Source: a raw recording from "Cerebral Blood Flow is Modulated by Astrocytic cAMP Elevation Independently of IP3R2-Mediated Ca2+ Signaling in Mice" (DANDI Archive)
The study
The authors ask whether a rise in astrocyte cAMP changes the diameter of brain vessels in mice, and whether any effect needs calcium release through IP3R2. bPAC, a bacterial enzyme that makes cAMP under blue light, is expressed in cortical astrocytes by AAV.

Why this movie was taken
It is one of several recordings of bPAC and control mice given a 25 ms blue-light pulse. This is a bPAC mouse (C57BL/6j female, about 10 weeks, ketamine-xylazine), somatosensory cortex from above, one-photon macroscope. Albumin-mScarlet labels blood plasma, so surface vessels are bright; astrocytes, cAMP and calcium are not shown. Left: fluorescence. Right: smoothed change from the first 18 s (grey none, white brighter, black dimmer; ±5%). Bright lines along both walls mean widening, dark lines narrowing; one bright and one dark wall is movement. Even brightening of all vessels can come from background bleaching. The clip is an excerpt: 150 frames, 0.8 s apart (4 raw frames averaged), 0 to 119.2 s. The pulse is expected at about 19 s, but is neither stored nor clearly visible. Small sideways shifts were corrected and broad brightness changes divided out. Scale not recorded.

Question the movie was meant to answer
Do the surface vessels change in width or brightness after the expected light pulse, and if so which ones, when and in which direction?

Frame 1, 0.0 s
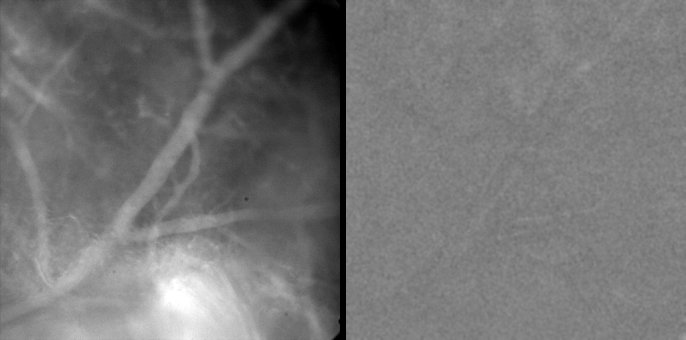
The pial vessels on the somatosensory cortex carry blood over the brain surface, and albumin-mScarlet in the plasma outlines their lumens: a wide trunk fed or drained by several branches, including a side branch leaving its lower part, a thin, curved vessel beside it and another vessel converging on its lower end. In arteries, a sleeve of smooth muscle sets the diameter. Its tone depends on calcium-driven contraction, opposed by relaxing signals such as cAMP within the muscle, nitric oxide and potassium. Astrocytes, unseen here, wrap penetrating and deeper vessels with endfeet and lie just under the pial surface, so they can release signals that reach the muscle. Veins have little muscle and mostly change passively. The experiment will raise cAMP inside astrocytes through bPAC and ask whether vessel tone follows; the light pulse is expected only at about 19 s.

The network is now in its unstimulated, anaesthetised state. Faint bright lines along both walls show most clearly on the side branch, but the trunk and the converging vessel are also slightly wider than their own 18 s mean, by roughly 1 to 2.5%. A widening shared by the whole network points to blood pressure or breathing more than to local vasomotion in one arteriole. Any later response must exceed this resting fluctuation.

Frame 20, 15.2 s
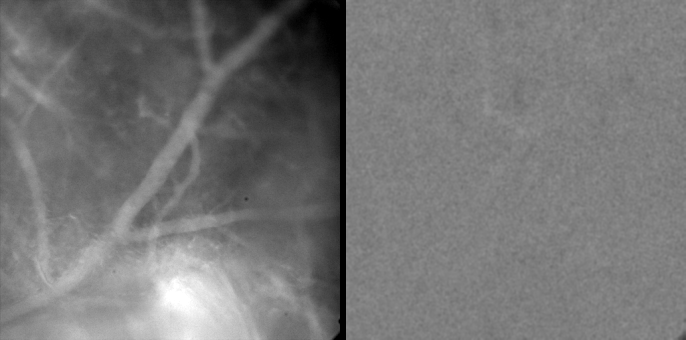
The large vessels settle to a steady resting calibre before the pulse, after one small shared swing. Their slight initial widening is gone by about 2 s, they are about 1% narrower than average at 5 to 6 s, and from 9 s they vary by little more than half a per cent. Trunk, side branch and the converging vessel move together, so a passing change in blood pressure or breathing explains this better than muscle tone in one vessel; no regular rhythm near 0.1 Hz, known as vasomotion in other cortical recordings, is evident. Their lumens also brighten very slightly over these seconds, so a slow upward drift is present without any light pulse.

Fine vessels already switch. The slanting segment beyond the side branch, beside the bright out-of-focus region, carries more label at 3.2 s and less at about 12 to 14 s. Varying red-cell content or slight movement could do this. Because both the shared swing and the local switching occur unstimulated, only a change that is larger, lasting or tied to the pulse would count as a response.

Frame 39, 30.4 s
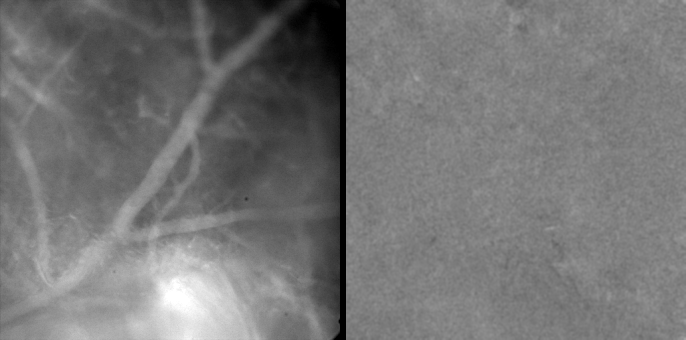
About 11 s after the expected pulse, the large surface vessels still hold their resting calibre, within about 1% of baseline, so any cAMP the astrocytes have made has not yet measurably changed arterial muscle tone. A short bright line at the side branch at 30.4 s is unpaired and fits slight movement better than dilation.

The fine vessels keep switching. The slanting segment beyond the side branch darkens along its length at 23.2 s, then a neighbouring vessel darkens from 25.6 s and is largely restored by about 30 s. These dark bands follow whole lumens, so passing red cells displacing plasma, or altered local flow, are possible as well as focus; the slanting segment did the same before the pulse. A tiny bright spot near the small crossing vessels persists from about 25 s.

Sensory-evoked dilation in other cortical work starts within one or two seconds, so nothing that fast is seen here. A slower route remains possible: in hippocampal neurons a 50 ms bPAC pulse gives a cAMP-gated current that peaks within about 1.2 s and halves over 10 s (PMC8522238), so any longer delay would probably lie in astrocyte signalling or muscle. Whether the pulse arrived cannot be confirmed.

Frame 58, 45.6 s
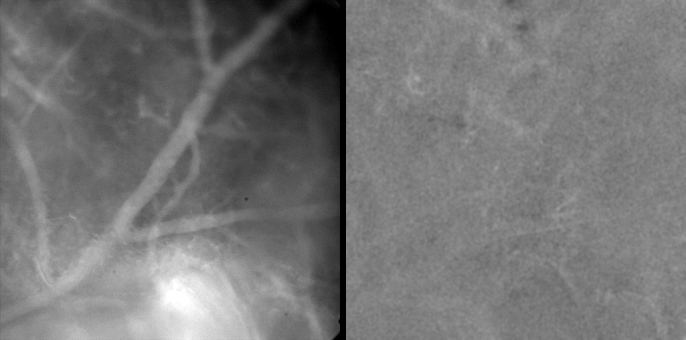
Several fine or out-of-focus vessels are changing their labelled-plasma content, while the large vessels hold their calibre until about 42 s and then begin to widen slightly together. From about 32 s a faint, broad bright band crosses the tissue around the small forked vessel toward the trunk; it almost disappears at 40.8 s, then returns. Another broad band, along the blurred vessel that meets the trunk's upper tributary, builds from about 35 s, whereas a fine vessel near the small crossing vessels slowly loses label. The tiny spot noted earlier has become a hook matching a fine vessel, so it is less isolated than I suggested.

A small vessel that widens below focus can brighten as a single band, since its walls are unresolved and its plasma volume rises. Slow relaxation of arteriolar muscle is therefore possible, but the opposite signs in neighbouring vessels argue against one network-wide relaxation.

From 43 s faint lines appear on both walls of the side branch, and trunk and side branch are about 1% wider. This lies within the resting range, so dilation driven by cAMP is not established.

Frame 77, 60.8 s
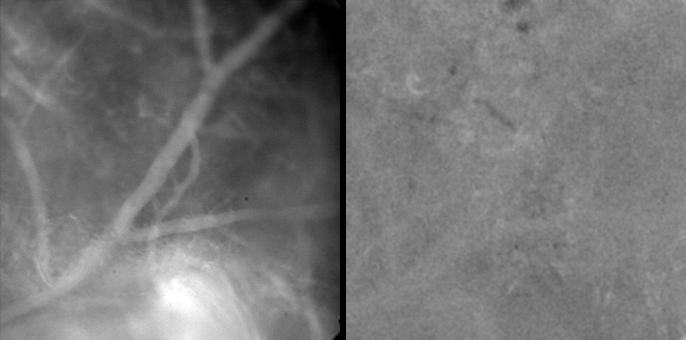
The large surface vessels widen briefly and together, then return. The trunk, its branches, the side branch and the converging vessel are about 2% wider at 46 to 51 s, with both walls moving outward, and are back by 52.8 s. A swell shared by every vessel and lasting several seconds suits a passing rise in blood or venous pressure better than cAMP relaxing arterial muscle, and it is little larger than the resting swing. It began some 24 s after the expected pulse, so a link cannot be excluded from this event alone. The lumens of the side branch and trunk are also slowly gaining signal.

The clearest local change is an exchange between two fine vessels. From about 50 s a segment of the small forked vessel loses label while a curved vessel between the fork and the trunk gains it; both peak near 58 to 59 s and remain changed at 60.8 s. Opposite signs in neighbours fit flow or red cells being rerouted between them, with narrowing of the forked segment or slight tilt as alternatives. The broad brightening near the fork was not a steady dilation, which weakens my suggestion of slow arteriolar relaxation.

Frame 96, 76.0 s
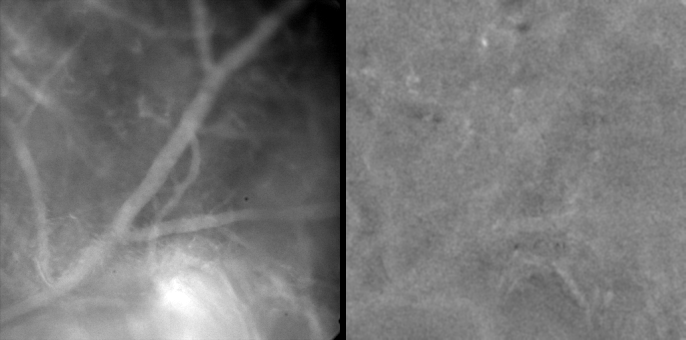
The whole surface network swells and then narrows within a few seconds, 47 to 56 s after the expected pulse. Trunk, its forks, side branch and converging vessel are about 2% wider at 66 to 70 s, fall to about 2% below baseline at 72 to 74 s, with the side branch near 4% below, and recover by about 76 s. Dark lines run along both walls of the side branch and the converging vessel at 73.6 s, so this is narrowing rather than sideways movement; the trunk's wall sharpness is unchanged, so defocus is a poor explanation. Every vessel responding at once points to a brief fall in blood or venous pressure, perhaps with a deep breath, rather than astrocyte cAMP acting on selected arteries. The trunk's lumen brightens at this moment even though it narrows.

The fine vessels also shift. The forked segment has regained its label by about 63 s as the curved neighbour loses its gain, which argues against lasting constriction. The slanting segment beyond the side branch gains label from 65.6 s, is strongest at 68.8 to 71.2 s, nearly loses it with the network-wide narrowing and partly regains it by 76 s. A slow cAMP-linked dilation remains unsupported.

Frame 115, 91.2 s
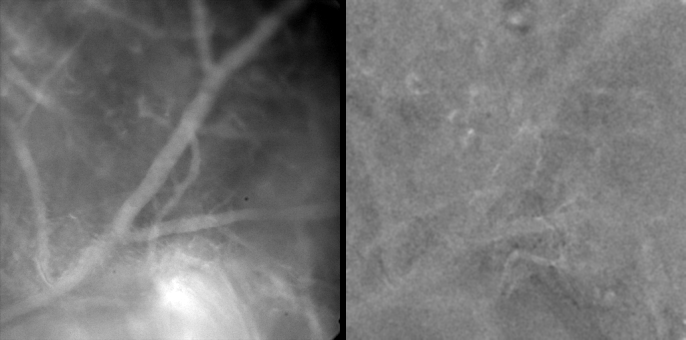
The large vessels rebound from their shared narrowing, then return close to resting calibre, 57 to 72 s after the expected pulse. At 77 to 78 s they are about 2% wider than baseline, with bright lines on both walls of the side branch, and by 80 s most of this has gone. A similar shared swell of about 2% recurs at 90 s, when a thin line on one wall of the trunk is most obvious. An overshoot after a dip in every vessel fits pressure being restored across the network, not one artery relaxing.

Beneath these swings, the lumens of the side branch and trunk continue the slow gain in plasma signal seen in earlier intervals. The gain fills the lumens without lasting wall pairs, so background bleaching is a simpler explanation than dilation; a falling red-cell fraction is possible.

The fine vessels remain changeable: the slanting segment beyond the side branch fades by about 84 s, an angular one brightens at 76.8 s and holds most of its gain from 82 s, and the broad blurred vessel meeting the upper tributary is losing the label it gained earlier. Such local switching suggests varying red-cell flow or focus, rather than a network-wide, cAMP-linked change in tone.

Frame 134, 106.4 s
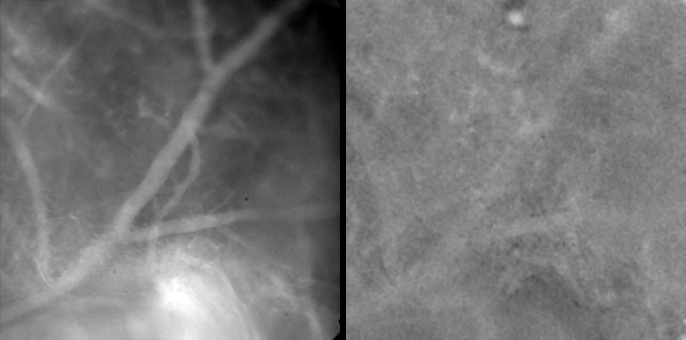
The large vessels make another small shared swell and otherwise stay about 1% above their baseline width, 72 to 87 s after the expected pulse. The wall lines on the trunk and thin curved vessel fade by 93.6 s, return at 98 to 101 s as the network widens by nearly 2%, then weaken again. Their timing matches earlier swells that involved every vessel, so a passing pressure change is likelier than local relaxation, though slight tissue movement probably adds to the one-sided look.

The side branch keeps gaining plasma signal, by about 0.6% relative to the tissue beside it, filling the lumen rather than splitting into two wall lines. The trunk shares it more faintly, including near its upper fork. A wide-field view would brighten if the lumen became deeper, but real dilation should show most at the walls; background bleaching is the simplest explanation.

The fine vessels keep switching: the angular segment loses much of its gain by about 104 to 106 s, while a curved one between the small forked vessel and the trunk's upper fork gains label. A compact patch near the trunk's upper tributary flashes at 101.6 s, then brightens abruptly from 104.8 s, too local and sudden to be vessel tone.

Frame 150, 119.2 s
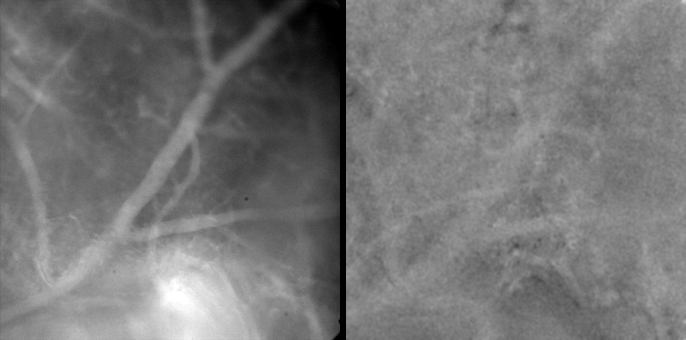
The large surface vessels end the excerpt about 1% above their baseline width, 87 to 100 s after the expected pulse, within the range of their resting swings. Their lumens finish brighter relative to neighbouring tissue, by about 0.75% in the side branch and 0.4% in the trunk, without lasting wall pairs. This gain has crept up at a nearly constant rate since before the pulse, and two control recordings show the same steady rise, rather larger at about 0.8 to 1.3%. It therefore needs neither bPAC nor dilation; background bleaching is the likely cause.

The fine vessels keep switching: the curved one near the upper fork partly fades by 115.2 s, the angular one returns at 108.8 s, weakens, then partly returns by 119.2 s, and the bright patch near the upper tributary ends abruptly after 114 s. The curved vessel beside the small fork regains label as the forked segment loses some, repeating their earlier exchange.

This recording therefore shows no clear dilation or constriction linked to the expected pulse, only brief width swings shared by the whole network. It does not rule out a cAMP effect: light delivery is unconfirmed, arteries cannot be identified with confidence, and changes too small to resolve, or in deeper arterioles and capillaries, could be missed.

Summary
Pial vessels carry blood over the cortex. In arteries, smooth-muscle tone sets diameter, and astrocytes near the vessels could release signals that relax or contract that muscle. bPAC should raise astrocyte cAMP, but only plasma albumin-mScarlet reports here. Before the expected pulse at about 19 s, trunk, side branch and the vessel converging on the trunk already shared a width swing of about 1 to 2%. No widening followed by 42 s. The network then widened together by about 2% at 46 to 51 s and 66 to 70 s, narrowed to 2 to 4% below baseline at 72 to 74 s, and rebounded at 77 to 78 s, with weaker swells near 90 and 100 s. Such synchrony suggests pressure or breathing, not local muscle relaxation. Fine vessels gained and lost label locally; from 50 to 62 s a forked segment dimmed while a curved neighbour brightened. All large lumens slowly brightened relative to tissue from the start, reaching about 0.4% in the trunk and 0.75% in the side branch.

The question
The movie answers this partly. Vessels do change width, but briefly, together and in both directions: wider at 47.2, 69.6 and 77.6 s, narrower at 73.6 s, when dark lines run along both walls of the side branch. These swings begin more than 20 s after the expected pulse, resemble the resting one and one of similar size shared by two vessels in a control recording before its pulse, and leave at most about 1% net widening. So neither dilation nor constriction caused by the pulse is demonstrated. Brightness rises slowly in the side branch and, less, the trunk, clearest at 119.2 s; it started before the pulse and is larger in two control recordings, so background bleaching explains it best. Fine vessels change without a common direction. Light delivery is unconfirmed, arteries are not identified, and small or deeper responses could be missed. One recording cannot exclude an effect of astrocyte cAMP.

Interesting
1. A whole-body event may briefly narrow the pial network. Every measured large vessel fell about 4% or more in width from 70 to 73 s, then overshot at 77.6 s, without loss of wall sharpness in the trunk. A deep breath or blood-pressure dip could do this. Confidence is moderate that the width change is real, low for its cause. Simultaneous breathing, arterial pressure and heart-rate recording would test it.

2. Two fine vessels may exchange flow. The forked segment lost label from 50 to 62 s as the curved vessel beside it gained label, and a weaker exchange appears near 20 s and at 115 to 119 s. Red cells may be rerouted between them; tilt or focus drift could contribute. Confidence is low to moderate. Two-photon line scans of red-cell flux in both vessels would test it.

3. A deeper vessel may respond slowly. The broad, blurred vessel meeting the trunk's upper tributary gained signal between about 30 and 40 s, held it to about 75 s and had lost it by about 103 s. Confidence is low: it also brightened briefly near 5 s, and its walls are unresolved. Repeated pulses with two-photon diameter measurements at that depth, in bPAC and control mice, would test it.

